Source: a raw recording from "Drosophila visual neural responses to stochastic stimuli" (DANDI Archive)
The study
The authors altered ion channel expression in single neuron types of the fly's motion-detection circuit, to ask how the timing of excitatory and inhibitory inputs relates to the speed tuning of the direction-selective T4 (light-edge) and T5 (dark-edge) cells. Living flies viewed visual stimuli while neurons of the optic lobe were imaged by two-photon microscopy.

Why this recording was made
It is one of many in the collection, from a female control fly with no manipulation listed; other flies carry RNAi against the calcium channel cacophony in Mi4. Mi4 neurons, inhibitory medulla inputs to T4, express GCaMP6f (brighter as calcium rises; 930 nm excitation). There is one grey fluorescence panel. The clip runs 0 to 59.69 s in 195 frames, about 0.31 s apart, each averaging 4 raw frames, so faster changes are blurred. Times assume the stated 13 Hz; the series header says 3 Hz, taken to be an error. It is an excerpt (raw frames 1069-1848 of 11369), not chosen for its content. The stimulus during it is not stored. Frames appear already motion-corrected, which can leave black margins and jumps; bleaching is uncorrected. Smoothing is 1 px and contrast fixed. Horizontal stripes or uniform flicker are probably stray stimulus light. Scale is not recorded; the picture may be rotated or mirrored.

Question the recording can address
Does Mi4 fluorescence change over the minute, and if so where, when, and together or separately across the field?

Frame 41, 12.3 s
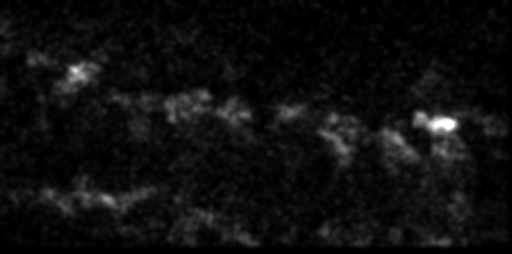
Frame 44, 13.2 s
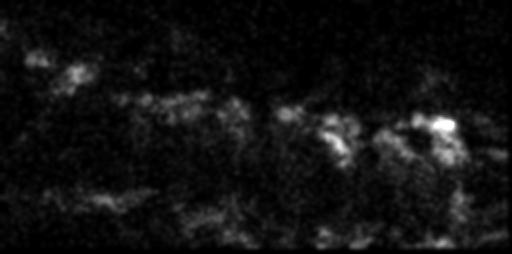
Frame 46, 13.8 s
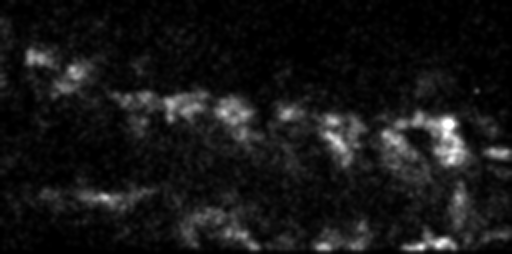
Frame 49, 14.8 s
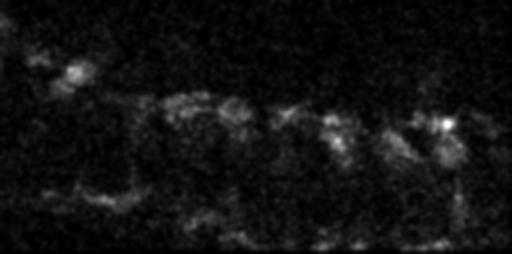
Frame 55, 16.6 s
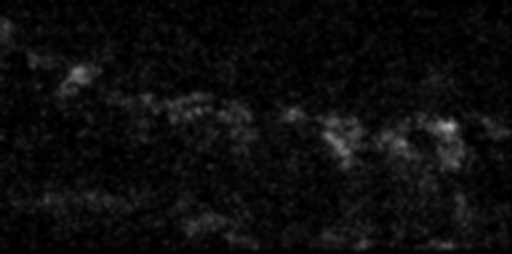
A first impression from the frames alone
Mi4 fluorescence falls across the field just as display light apparently comes on, opposite to the expected ON response. Seen: arbors peak at 14.2 s, then most lose about half to three quarters of their signal by about 16.6 s, while the background steps up and stays raised, so neither laser nor detector simply dropped. Known: Mi4 depolarizes to local brightening in other work, so a plain light step should not lower its calcium. Inference: wide-field surround inhibition, or input that falls when the display changes, could lower calcium in many columns together. The lower far-end strand also breaks into haze, so a startle movement out of focus is my favoured cause for much of it. In another control fly a similar step gives only about a 10% fall.

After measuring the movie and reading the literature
Mi4 calcium falls when display light appears
In one fly nearly all imaged Mi4 nerve-cell branches dimmed within about two seconds of stray display light appearing, while at the matching moment in two other flies some branches dimmed, some stayed the same and some brightened.

What caused the fall cannot be tested here: there is no stimulus log, no map of where each column looks and no red marker. What can be said is when and where calcium signal fell, and whether the tissue moved.

Mi4 cells inhibit T4 and, in voltage recordings, follow luminance positively at their receptive-field centre (PMC8891015). A collapse of Mi4 signal as the display seems to come on is therefore unexpected. In the main fly it is there. The signal loses about 70% from a transient peak at 14.15 s to 16.6 s. Against the pre-step median all 13 arbors fall to 0.23-0.67. Of 57 unselected tiles 53 fall and none rise, a count matched at none of 122 other start points. Background rises 1.5-fold and begins to flicker, so laser or detector loss is not the cause. The first reader favoured a startle out of focus; shifts stay within 1 px and the fine arbor pattern is preserved as well across the step as before it (0.90 each).

Two other clips contain a background step. In 3 of 3 the largest sustained mean fall is within one frame of it, and the steps sit about 780 s before the end of recordings of different length. That is a programmed transition. I infer the main stochastic stimulus, as in a similar design with stimulus bleed-through (PMC6823504).

The other flies do not repeat a field-wide fall. In the second control 16 of 50 tiles fall, 30 are unchanged and 4 rise, barely beyond the null maximum of 15. In the cac-RNAi fly 33 of 58 fall and 14 rise, and the fine pattern changes enough (r about 0.77 against 0.98-0.99) that a focus change is not excluded. That fly also shows six earlier episodes of similar pattern without the one-frame light jump, which fits unseen probes or behavioural state. In the main fly, too, signal swung up to twofold before the step.

My reading: a real calcium drop tied to a display transition in the main fly, and a mixed, location-dependent change in two others. Surround inhibition, adaptation, or the end of an earlier drive would all fit. 'Opposite to the ON response' is unproven, since nothing shows that the falling columns saw a local brightening. Four-frame averaging could blur but not create the fall; the one-minute excerpt leaves one step per fly. The source paper could not be opened. The full recordings with stimulus files would decide.

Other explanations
1. End of an earlier probe stimulus or drive, calcium relaxing to a lower level (0.30). For: pre-step activity is high and episodic in 3 of 3 flies; main arbors mostly stay low afterwards. Against: pre-step background in the controls shows no strong flicker, though a dim probe would leak little.

2. Startle movement or defocus, the first reader's favourite (main fly 0.07; cac-RNAi fly perhaps 0.3). Against in main: shift at most 1 px, pattern r = 0.90 vs 0.90 pre-pre, lasting level. For, in the cac-RNAi fly: template correlation falls 0.99 to 0.67 and regional patterns to 0.76-0.77.

3. Behavioural state (0.12). For: 6 of 6 earlier episodes in the cac-RNAi fly show left up 4.4-6.3x, right down to 0.55-0.63, pattern r 0.54-0.84 with the step, without the comparable one-frame background jump; so a similar pattern arises without that step. They may instead be unseen probes. Against: the step is programme-locked in 3 of 3.

4. Bleaching, laser or detector drop (under 0.03). Against: background rises as arbors fall; later bursts recover; some tiles rise in two flies.

5. Coincidence with spontaneous swings (0.05). For: pre-step swings up to about 2-fold in main; in rec_15982878 16 falling tiles barely exceed the null maximum of 15. Against: 0 of 122 main start points match, alignment in 3 of 3.

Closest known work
NEAREST: PMC8891015 (passages opened). Mi4 membrane potential correlates positively with luminance at the receptive-field centre under binary white noise. Same cell type and stimulus class; differs in being voltage and centre receptive field, not mean calcium at programme onset. Left as new: a net drop in Mi4 calcium at the transition in 3 of 3 steps, near field-wide in 1.

PMC6823504 (passages opened): about 10 min full-field stochastic binary stimulus, about 13 Hz two-photon imaging, stimulus bleed-through subtracted. Supports reading the step as display light; cell is Mi1, no baseline fall in the passages read.

PMC8371135 (passages opened): Tm9, Tm2 and CT1 show calcium decreases to ON stimuli when baseline is raised. Same kind of decrease; different cells and OFF polarity.

PMC11450186 (passages opened): wide-field divisive luminance gain control in Tm neurons. Mechanism lead only.

PMC13211874 (passages opened): C2/C3 feedback onto ON-pathway neurons including L5, the main Mi4 input. Circuit lead only.

Two ids tried from memory were not in the collection, so older Mi4 calcium papers were not checked.

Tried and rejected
Registration shift and black-margin check: no jump at the step. Sharpness index: no blur, but noise-inflated; replaced by pattern correlation. Row striping: not clearly increased in main. The cac-RNAi episodes as earlier light flashes: background rise is about one grey level and could be haze, so not claimed. The 'left up threefold, right down to a fifth' traces used pixels picked by the direction of change, which exaggerates them; replaced by unselected tiles. The 6 cac-RNAi ROIs of a check all fell, but missed the rising left set. First registration run failed and was repeated. The first reader's 'about 10% in another control' is right as a median (0.93 tiles; 0.90 pixels) but hides four of 8 ROIs at 0.37-0.66.

